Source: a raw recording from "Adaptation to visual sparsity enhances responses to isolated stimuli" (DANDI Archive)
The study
The authors image genetically targeted neurons of the motion-vision pathways in the optic lobe of living, head-fixed female Drosophila (2-7 days old) viewing light and dark patterns. The optic lobe has repeating columns, neighbouring columns serving neighbouring points of the visual field, and separates brightening (ON) from darkening (OFF) signals. They ask how these neurons adapt to stimulus sparsity, i.e. whether contrast changes are rare and isolated or dense.

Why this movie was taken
It is one of many recordings across several cell types, here Mi1, ON-pathway medulla cells expressing GCaMP6f (brighter = more calcium; UASGC6f; R19F01). Top: fluorescence, one plane. Bottom: change from each pixel's clip median (grey none, white brighter, black dimmer), smoothed more. It shows the first minute (0-59.69 s, 195 frames) of a 6 min recording; 4 raw frames are averaged per frame, at a stated 13 raw frames/s (the file also carries a conflicting 3). Background is subtracted and contrast fixed. Stimulus identity and times, and scale, are not recorded; the view may be rotated or mirrored. Speckle is photon noise; paired black and white edges may be motion; faint stripes may be stray stimulus light. The clip was not chosen for its content and may be uneventful.

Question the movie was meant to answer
Does calcium in Mi1 neurons change during the recording, and if so when, where and in which direction?

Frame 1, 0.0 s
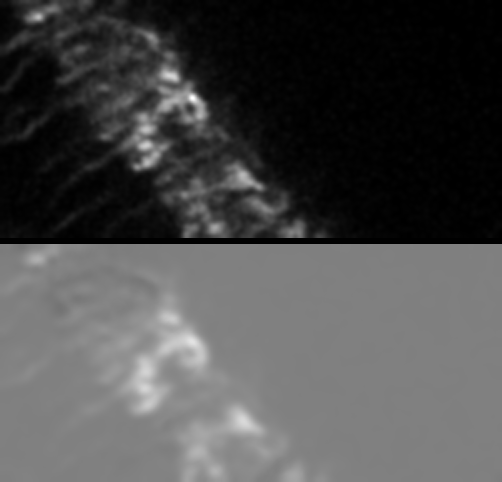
Mi1 neurons are columnar cells of the medulla, about one per column, so each reports on roughly one point of visual space. In other work, the lamina neuron L1 depolarises to darkening and inhibits Mi1 with glutamate. Brightening lifts that inhibition, Mi1 depolarises, calcium enters, and its cholinergic output excites T4, the first direction-selective cells of the ON pathway. The chloride channel GluClα is needed for this response when lost from the whole brain, but not when lost from Mi1 alone, and GABA receptors share the task (PMC6845231). Mi1 arbors lie mainly in layers M1, M5 and M9/M10. Here GCaMP6f fills a band of knotted arbors joined on one side by thin, roughly parallel neurites. With no labelled processes or somata on the other side, the band is probably the M9/M10 terminals, though the layer cannot be confirmed.

The experiment asks how these cells adjust their responses when contrast changes are rare or dense; this clip can show only when and where calcium changes, since stimulus times are missing.

Calcium is already uneven at the start. Arbor clusters in the middle and at the lower end of the band, plus a spot at the upper end, stand above their clip medians, while intervening arbors sit near theirs and a broad upper arbor shows slightly dimmer edges. The brightening is mostly one-signed and follows the arbors, which favours locally active columns over tissue shift, but whether light or spontaneous activity drives them is unknown.

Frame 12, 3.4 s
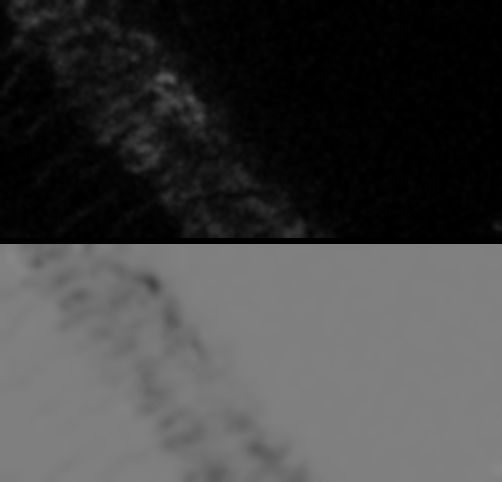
Calcium falls across the whole Mi1 band as one smooth decline. Arbors and neurites peak together at about 0.3 s. The band's mean signal then drops almost exponentially, with a time constant near 1.3 s, from twice its clip median to just under half of it by 3.4 s. Columns differ in pace: at 1.8 s the upper and lower ends are already well under their medians while the middle clusters still sit slightly above theirs, and by 3.4 s nearly all arbors, and the neurites feeding them, are dim.

So gradual a decline probably follows waning drive rather than calcium clearance and GCaMP6f decay alone. In other work Mi1's response to a light step peaks and relaxes to a plateau within 2 s (PMC6845231). Several other cell types in this data set also begin their recordings with a brief calcium rise, so the laser or the screen coming on is a likely trigger, though neither is recorded. Bleaching alone cannot explain the fall, since values below the median this early mean many later frames are brighter. Arbors keep their places, so focal drift is unlikely to matter much.

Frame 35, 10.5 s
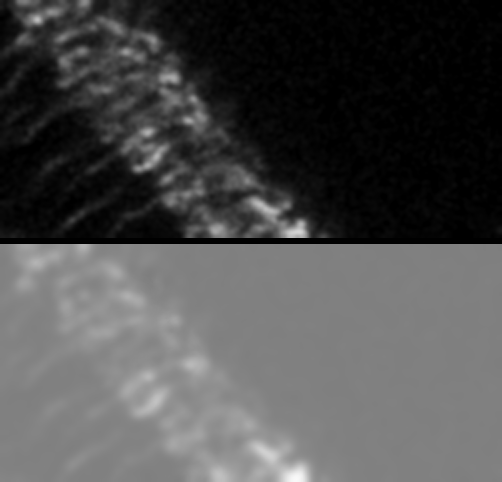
Mi1 calcium now pulses across the whole band with a regular beat of about 2.0 s. After a last low at 3.7 s, all columns rise within the same 0.3 s at about 4.2, 6.2, 8.2 and 10.2 s. They stay high for roughly a second and fall to about half their clip medians in between, and the incoming neurites follow the arbors.

So regular and synchronous a beat points to wide-field light that brightens and darkens once every 2 s, releasing and restoring L1 inhibition in all columns together. In another fly of this data set, OFF-pathway Tm2 cells pulse at the same period and rise as Mi1 falls here, as a shared flashing stimulus would predict. The stimulus itself is not recorded.

Timing is shared but strength is not. The upper columns reach about 1.5 times their medians in each pulse, while most lower columns grow from little above theirs to about twice by the third pulse. The extreme lower terminal is strong throughout, and the outer upper arbor barely reaches its median. Local contrast or a slow recovery of gain could explain this. Arbors return in place and unlabelled tissue stays dark, arguing against drift or stray light.

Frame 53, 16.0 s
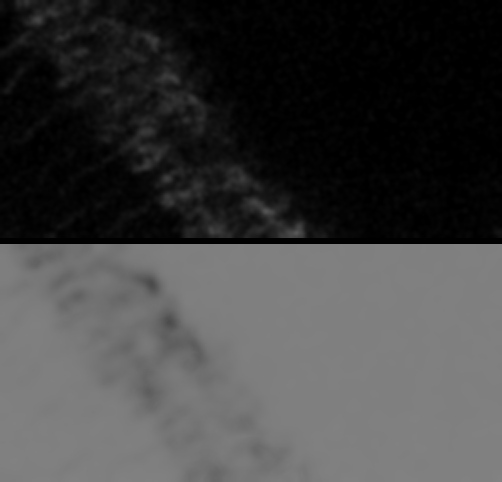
Mi1 columns keep the same 2 s beat but differ in the shape and size of each pulse. The pulse that began at 10.2 s is over by 12.0 s, and two more start at about 12.2 and 14.3 s, in all columns within one 0.3 s step. By 13.8 and 16.0 s all are low again. The columns therefore rise and fall together, as wide-field brightening and darkening relayed through L1 would make them.

Within a pulse the response differs along the band. At 11.4 s the lower arbors are still falling from a higher peak, so they sit above their medians while middle arbors and an outer upper arbor have dropped below theirs. In the 14.3 s pulse the arched upper arbors peak at 14.5 s and are back at their medians by 15.1 s, while lower arbors climb to about twice theirs or more. Upper columns thus give briefer responses than lower ones, probably through differences in local contrast, surround inhibition or adaptation.

Peak size changes little from pulse to pulse in this stretch. Each fall takes about 0.4 s to halve, which fits calcium clearance and GCaMP6f decay, and arbors hold position.

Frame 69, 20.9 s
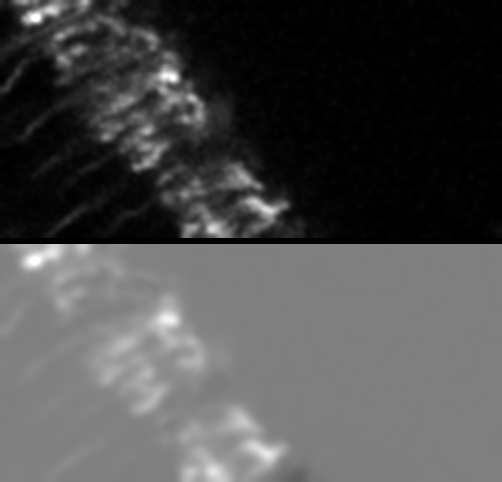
Mi1 columns give one more pulse on the 2 s beat, then the beat stops and calcium rebuilds cluster by cluster. The pulse starts at about 16.2 s in all columns. At 16.9 s it is strongest in the terminal at the extreme lower end and weak in the arched upper arbors. By 17.5 s most arbors are near or under their medians while that terminal lingers above, and by 18.5 s all are low. No pulse comes when the next is due near 18.2 s, so the flashing light that probably set the beat has ended.

The second rise takes over two seconds and builds in steps. Middle arbors lead at 19.4 s, the upper-end spot and a lower cluster are clearly up by 20.0 s, and nearly all columns and their neurites are high at 20.9 s. The extreme lower terminal, leader of the last pulse, stays below its median beside strongly active neighbours. Because those neighbours hold position, tissue shift is an unlikely cause.

Probably different points of the visual field brightened at different times, with L1 inhibition persisting in that last column. Recruitment jumps between separate clusters, so it does not look like a wave spreading from cell to cell.

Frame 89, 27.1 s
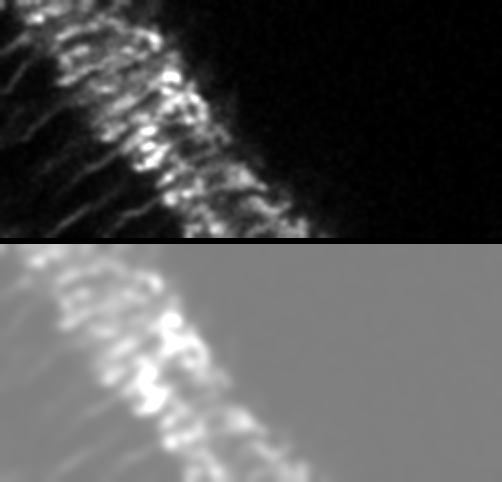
Mi1 calcium stays above the clip median over much of the band throughout, unlike the earlier pulses. From 20.9 to 23.1 s the middle and lower clusters hold much the same map, with only a modest decline by 24.0 s.

The columns then diverge. The extreme lower terminal, still below its median at 21.8 s, recovers by 24.0 s and becomes one of the brightest by 24.9 s, so its silence was temporary. It and the extreme upper cluster peak together around 25.2-25.5 s. By 26.2 s both have fallen, along with the lower clusters, while the middle keeps its level. Upper arbors then climb steeply and peak at 26.8 s; by 27.1 s they are falling as middle arbors reach their maximum and lower ones start to rise. Neurites follow, the uppermost already dimming as one entering the lower band brightens with the arbor at its tip.

Probably slow or repeated local brightening relieved L1 inhibition first. The final rise runs from the upper end toward the middle, as expected if a bright feature begins to cross visual space; a spontaneous wave could look alike. Uniform stray light does not fit columns peaking in turn.

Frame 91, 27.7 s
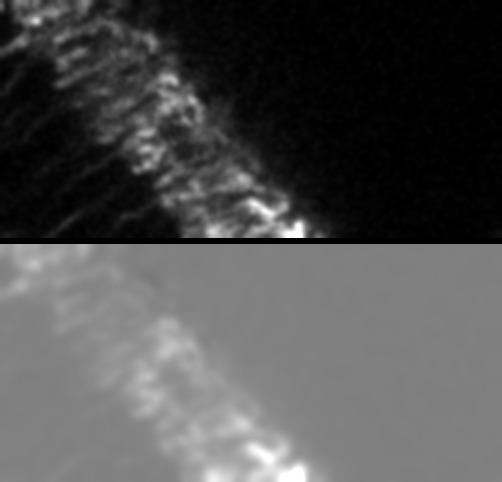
Mi1 columns complete a passage of activity from the upper end of the band to the lower end. By 27.4 s the upper and middle arbors are already falling, while the elongated arbor peaks and the extreme lower terminal rises sharply. By 27.7 s that terminal is at its maximum, over four times its clip median, and every other group except the extreme upper cluster is fading. Counted from the upper arbors' peak, the crossing takes about 0.9 s, and the moment of rise shifts evenly along the band.

Opposite changes in neighbouring columns at the same moment need local input, so the near band-wide brightness at 27.1 s was staggered responses overlapping rather than one common event. A bright feature crossing visual space, relieving L1 inhibition column by column, would probably give so even an order, though a spontaneous wave could too.

At the upper end, the extreme cluster and its neurite begin to rise again by 27.7 s while the arched arbors are still falling, which suggests a separate local input. The tissue shifts slightly, which could affect edges but not the large lower rise.

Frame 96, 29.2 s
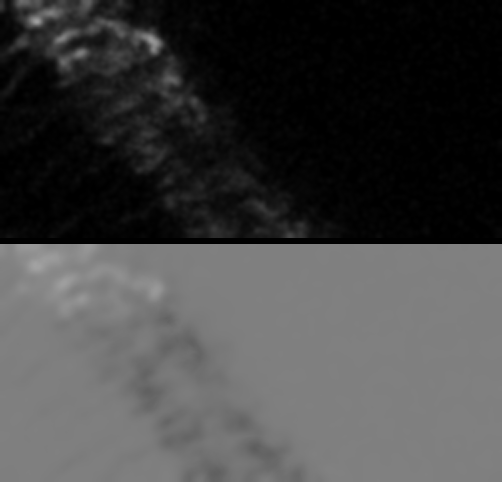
Mi1 columns at the upper end of the band now rise while the rest shut down. From 27.7 to 28.3 s the upper-end cluster and the arched arbors beside it climb, including the outer arbor that has often lagged, and the adjoining neurite stays bright. Over the same 0.6 s the middle arbors fall to near their clip medians and the lower terminals lose about half of their signal or more. The upper group holds through 28.6 s, then fades by 29.2 s without reaching its median. Meanwhile the other columns sink below theirs, the extreme lower terminal last, which keeps the upper-to-lower order of the passage that recruited them.

The upper end therefore responds twice within two seconds, first as the start of that passage and again after it reached the lower end. This second response stays confined to the upper columns, so a further bright feature reaching only their points of visual space, or local brightening there, is likely. Below-median calcium elsewhere probably reflects renewed L1 inhibition as those points darken, though simple decay toward a low baseline could look the same. The opposite changes rule out bleaching or a uniform loss of focus as the main cause.

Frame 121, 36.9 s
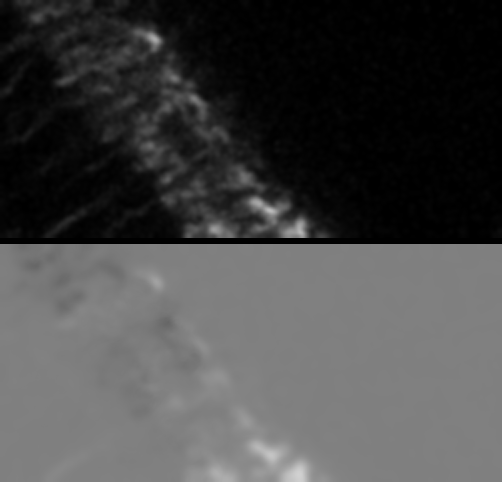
Mi1 columns settle into several seconds of weak, nearly flat activity, then the lower end of the band responds strongly. At 30.5 s the upper group has faded and nearly every arbor is at or below its clip median, completing the shutdown. By 31.7 s upper and inner-edge arbors have recovered to around or just above their medians, while the extreme lower terminal stays suppressed. From then until about 36.6 s the band's mean holds close to 0.84 of its median. Local departures are small: a slight lower-band rise at 34.5 s is gone by 35.7 s.

The lower terminals and the elongated arbor beside them begin to rise at 36.0 s and are strongly active by 36.9 s. The outer upper arbor is only modestly raised by then, while other upper-end arbors sit below their medians. Probably a local brightening relieved L1 inhibition in those lower columns, after a period of steady or balanced input; spontaneous activity remains possible. One incoming neurite is raised at 35.7 s, before the lower terminals rise, so it may serve another column. The same lower arbors fired strongly at 27.4 s, so they remain responsive.

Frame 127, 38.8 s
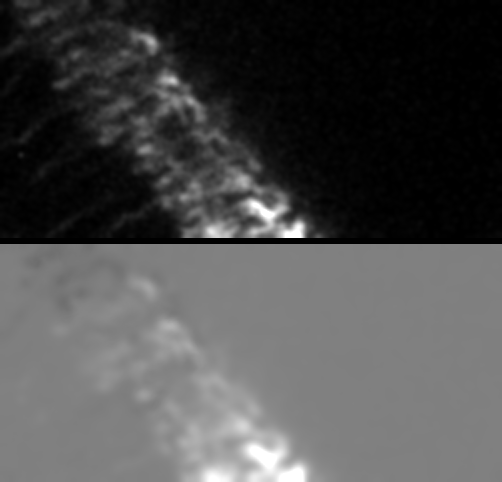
Mi1 columns at the lower end of the band respond twice within about two seconds, while the rest of the band joins and leaves between the two peaks. The extreme lower terminal strengthens to 37.2-37.5 s, fades but stays above its clip median at 38.2 s, then rises again by 38.5 s. By 38.8 s the elongated arbor beside it is brighter than in the first response. Meanwhile middle arbors climb by 37.5 s and upper arbors by 37.8-38.2 s. The upper end then drops to or below its medians by 38.8 s.

This lower-to-upper order could reflect a brightening that moves across visual space, but the outer upper arbor was active from the start, so staggered local inputs fit at least as well. The second lower rise probably marks renewed relief from L1 inhibition; its larger size may come from stronger input or from calcium left by the first response. The tissue shifts slightly by 38.8 s, too little to explain opposite changes at the two ends.

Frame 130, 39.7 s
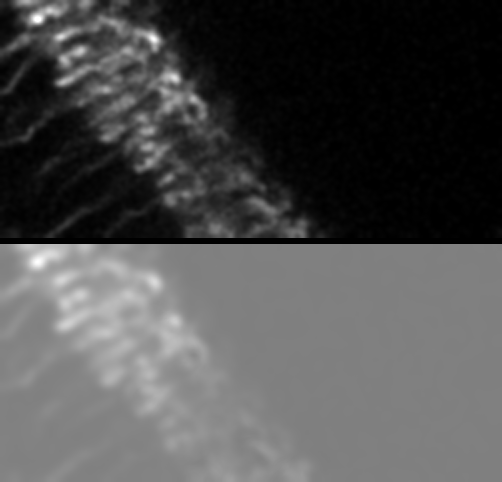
Mi1 columns now activate in sequence from the lower end of the band to the upper end, in about 0.9 s. The lower terminals lead at 38.8 s. By 39.1 s they are weakening as lower-middle and middle arbors climb, while upper-end arbors stay below their clip medians. The peak moves to middle and upper-middle arbors by 39.4 s and to the extreme upper end by 39.7 s, when the lower terminals are only slightly above their medians. Neurites follow the same order: those entering the lower band are bright at 39.1 s, the upper ones at 39.7 s.

Because neighbouring columns view neighbouring points, a bright bar or edge crossing visual space would probably do this, relieving L1 inhibition column by column, with the fading behind it from re-darkening or a transient response. A spontaneous travelling wave remains possible. My previous note gave staggered local inputs equal weight; this orderly repeat of lower-to-upper recruitment now favours motion, at least here.

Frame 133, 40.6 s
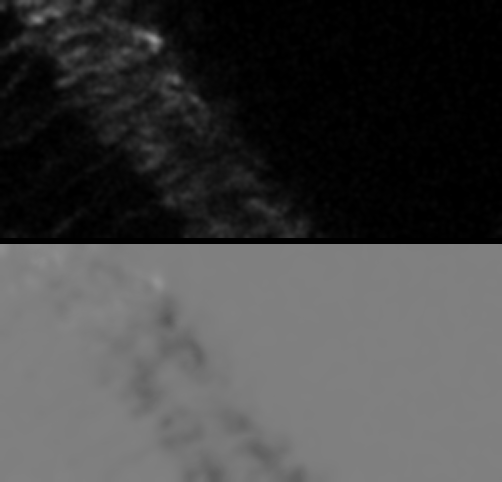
Mi1 calcium now collapses across the band, with the lower end leading and the upper end trailing, the same order in which the columns were recruited. By 40.0 s the lower terminals have slipped below their clip medians and the middle arbors are close to theirs, while the extreme upper end stays strongly active. The upper-end signal drops sharply by 40.3 s, and by 40.6 s lower and middle arbors are below their medians with upper ones near theirs. Incoming neurites fade along with the arbors.

The fall travels as evenly as the rise did. The moment at which a column has lost half its signal moves from about 39.4 s at the lower end to 40.3 s at the upper end, so each column stays active for about 0.8 s. A bright feature leaving each column's point in turn, letting L1 inhibition return, would probably give this; a transient Mi1 response to each brightening could look the same, but one shared darkening fits poorly. The fast early loss agrees with calcium clearance plus GCaMP6f decay. The outer upper arbor ends slightly above its median, but slight tissue movement makes that uncertain.

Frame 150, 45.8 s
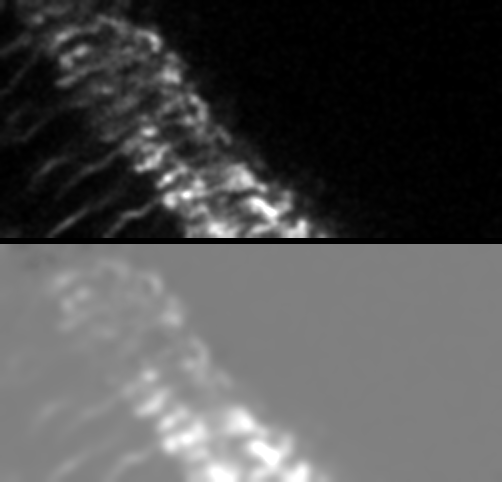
Mi1 columns go through one of the deepest and longest troughs so far, then switch on from the lower end of the band. After the rapid fall, calcium sinks more slowly until 42.5-43.1 s, when even the lingering outer upper arbor and the upper end are below their clip medians. Sustained L1 inhibition during darkening would probably hold them there. The full rebound rules out bleaching.

Recovery starts weakly at 44.0 s in several arbors and incoming neurites, while nearly all are still under their medians. By 44.9 s the elongated lower arbor, its neighbours and the arched upper arbors are above their medians, while the middle still lags. The lower end then rises steeply: the extreme lower terminal peaks at 45.5 s, over four times its median. By 45.8 s it is falling, the arbors next to it along the band are at their peak and middle arbors are climbing, while the extreme upper end sits slightly under its median.

The slow recovery at two separated places suggests weak shared or local drive. The steep rise instead advances from the lower end, so a bright feature entering visual space on that side is likely; spontaneous drive remains possible. The large response could reflect gain regained during the quiet, or simply stronger input.

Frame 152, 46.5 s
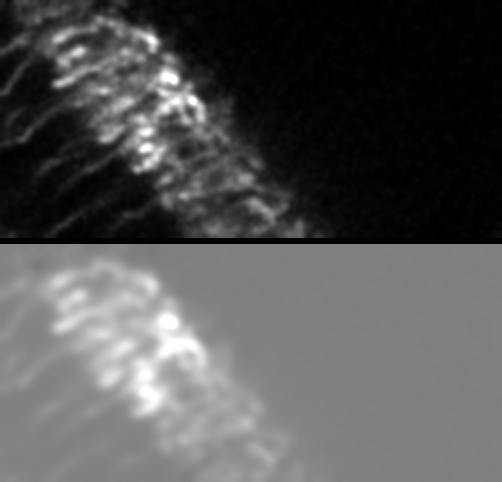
Mi1 columns carry the rise that began at the lower end of the band on toward the upper end. The lower terminals and elongated arbor lead at 45.8 s. By 46.2 s they are fading while the inner middle cluster is more than three times its clip median. By 46.5 s the upper-middle and arched arbors have climbed sharply, the middle cluster is still high, and the lower arbors are only modestly above their medians. The extreme upper cluster is still near its median. Neurites entering the lower band dim as those serving the upper band brighten, so whole cells change together.

This repeats the order of the sweep near 39 s, but more slowly, with recruitment moving evenly from column to column. A bright feature moving across visual space more slowly, relieving L1 inhibition column by column, would probably produce it. The weak early rise of the arched arbors implies some shared or separate input as well, and a spontaneous wave is not excluded. Slight tissue shift cannot explain opposite changes at the two ends.

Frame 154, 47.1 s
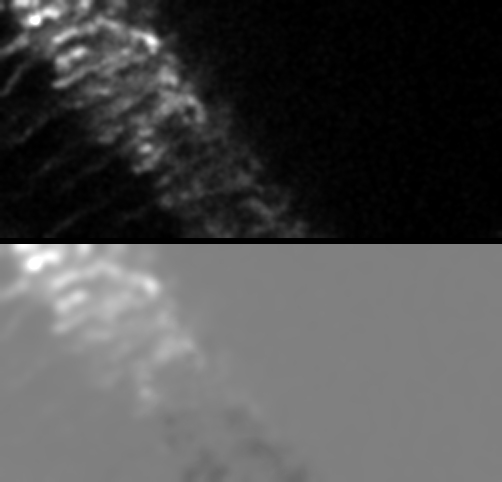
Mi1 activity completes its passage to the extreme upper end of the band, with calcium falling behind it in the same order. At 46.8 s the arched upper arbors peak and the extreme upper cluster begins a steep rise, while middle arbors drop quickly and the lowest terminals slip below their clip medians. By 47.1 s the extreme upper cluster is the most active part of the band, the arched arbors are starting to fade, middle arbors are only modestly raised and most lower ones are suppressed. The uppermost neurite stays bright as the others dim.

The whole passage, about 1.5 s from the peak of the extreme lower terminal, probably follows a bright feature crossing visual space, with L1 inhibition returning behind it. A shared darkening alone cannot make the last columns rise while the others fall, but a spontaneous wave could.

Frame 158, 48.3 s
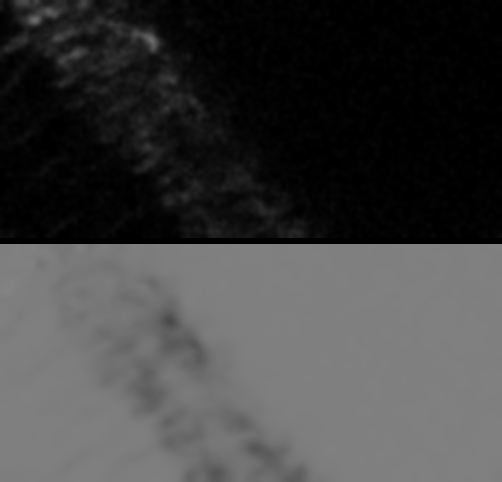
Mi1 columns shut down from the lower end of the band toward the upper end, ending the passage of activity. By 47.4 s the middle arbors have fallen close to their clip medians while the arched and extreme upper arbors, though already dropping, stay well above theirs. By 47.7 s the middle is below its medians and the upper end only modestly raised, and by 48.0 s nearly every arbor is at or under its median. The change to 48.3 s is small. Incoming neurites fade too, so whole cells lose calcium.

The extreme upper cluster loses most of its signal within about 0.6 s of its peak, fitting fast calcium clearance and GCaMP6f decay once drive ends. The lowest terminals, already suppressed, still halve to about 0.3 of their medians before flattening by 48.3 s, perhaps nearing a floor set by returning L1 inhibition.

The fall repeats the order seen near 40 s, as expected if a bright feature leaves each column's point in turn. However, the middle and upper columns lose half their signal closer together in time than they were recruited, so a common darkening may have cut the last responses short.

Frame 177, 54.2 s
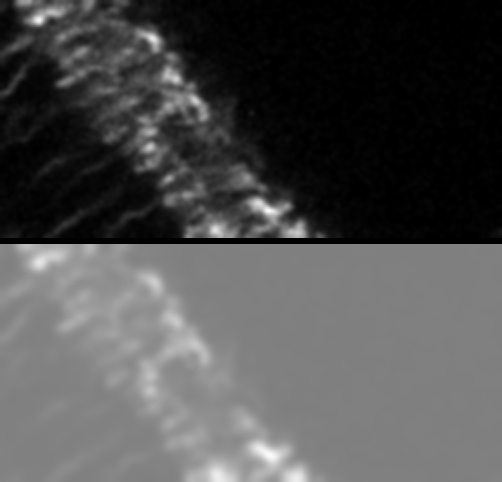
Mi1 columns stay silent about a second longer, then switch back on in steps over roughly four seconds. At 49.2 s even the extreme upper cluster is below its clip median, while the lower terminals barely change at about 0.3 of theirs, consistent with a floor set by L1 inhibition or by the indicator. Upper and middle arbors begin to recover at 50.2 s, and by 51.1 s several middle arbors and their incoming neurites are slightly above their medians, with the lower end still suppressed.

The inner lower terminals and elongated arbor join by 52.3 s, and a middle cluster peaks at 53.2 s, while the extreme lower terminal remains below its median. From 53.8 s most of the band climbs together, that terminal most steeply, and by 54.2 s nearly every column is high.

Unlike the sweeps near 39 and 46 s, this recovery is slow and jumps between clusters in no steady order along the band. It suggests separate local brightenings over a slowly rising shared drive, perhaps increasing mean light, followed by a broader input. Spontaneous activity is not excluded.

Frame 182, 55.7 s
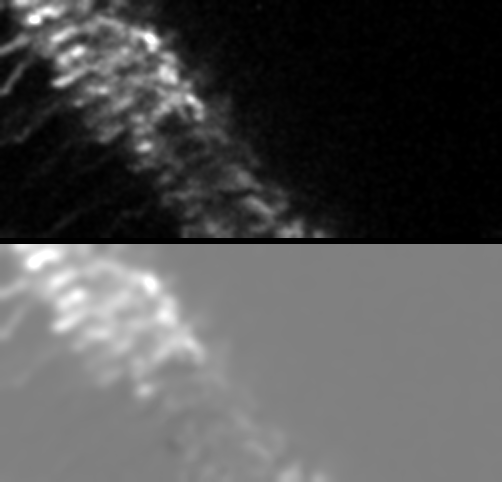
Mi1 columns let their shared response decay, then the upper half of the band fires again without the lower half. Calcium stays high to 54.8 s, with the extreme lower terminal peaking at 54.5-54.8 s. It then drops nearly everywhere by 55.1 s, and middle arbors reach their clip medians by 55.4 s. By then the extreme upper cluster has already risen steeply. By 55.7 s the arched and upper-middle arbors and the upper neurites are strongly active too, down to a fairly sharp limit in the middle, while lower arbors and their neurites keep fading.

This recruitment starts at the upper end, opposite to the sweeps near 39 and 46 s and like the one near 27 s. The extreme cluster peaks first and the arched arbors follow 0.3 s later, so a bright feature entering from that side of visual space and relieving L1 inhibition in turn is likelier than a bright patch appearing over all the upper columns at once. Spontaneous activity remains possible. The upper arbors' rebound within 0.3 s shows they were still responsive after their earlier response; slight tissue shift cannot explain so large a split.

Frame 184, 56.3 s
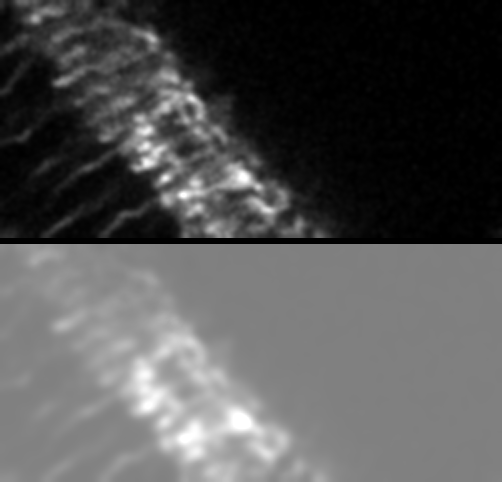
Mi1 columns now pass activity from the upper end of the band toward the lower end, the reverse of the sweeps near 39 and 46 s and the same direction as the one near 27 s. By 56.0 s the extreme upper and arched arbors are already fading, while arbors in the middle rise sharply past the limit seen at 55.7 s. By 56.3 s the peak has reached the lower-middle and inner lower arbors, and the uppermost ones have fallen to between one and two times their clip medians. Neurites follow in the same order, the lower ones brightening last. The extreme lower terminal is not yet strongly recruited.

The sharp limit was therefore a moving front. A bright feature crossing visual space probably relieves L1 inhibition column by column, here more slowly than in the 27 s sweep, though a spontaneous wave remains possible. Sweeps both ways fit other work in which T4 extracts direction from inputs that are not themselves direction-selective (PMC6917495).

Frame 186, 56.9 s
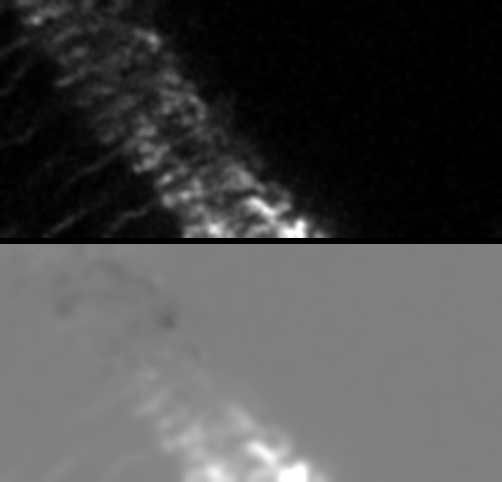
Mi1 activity completes its passage to the extreme lower end of the band, with calcium falling behind it. By 56.6 s the elongated arbor and the inner lower terminals are strongly active and the extreme lower terminal is climbing steeply, while middle arbors have already dropped and upper ones are close to their clip medians. By 56.9 s the extreme lower terminal is the most active part of the band, the elongated arbor and inner lower terminals are beginning to fade, and several arched and upper arbors have slipped slightly below their medians. Incoming neurites dim as well.

From the extreme upper peak at about 55.4 s, the passage takes roughly 1.5 s, the same as the opposite sweep near 46 s and slower than the 0.9 s passages near 27 and 39 s. Two matched speeds, each used in both directions, look like programmed moving features. OFF-pathway Tm2 cells in another fly of this data set also sweep at about these four times, with the same alternation of direction, which makes a spontaneous wave unlikely. A bright feature crossing visual space, with L1 inhibition returning behind it, probably explains this, although the stimulus is not recorded.

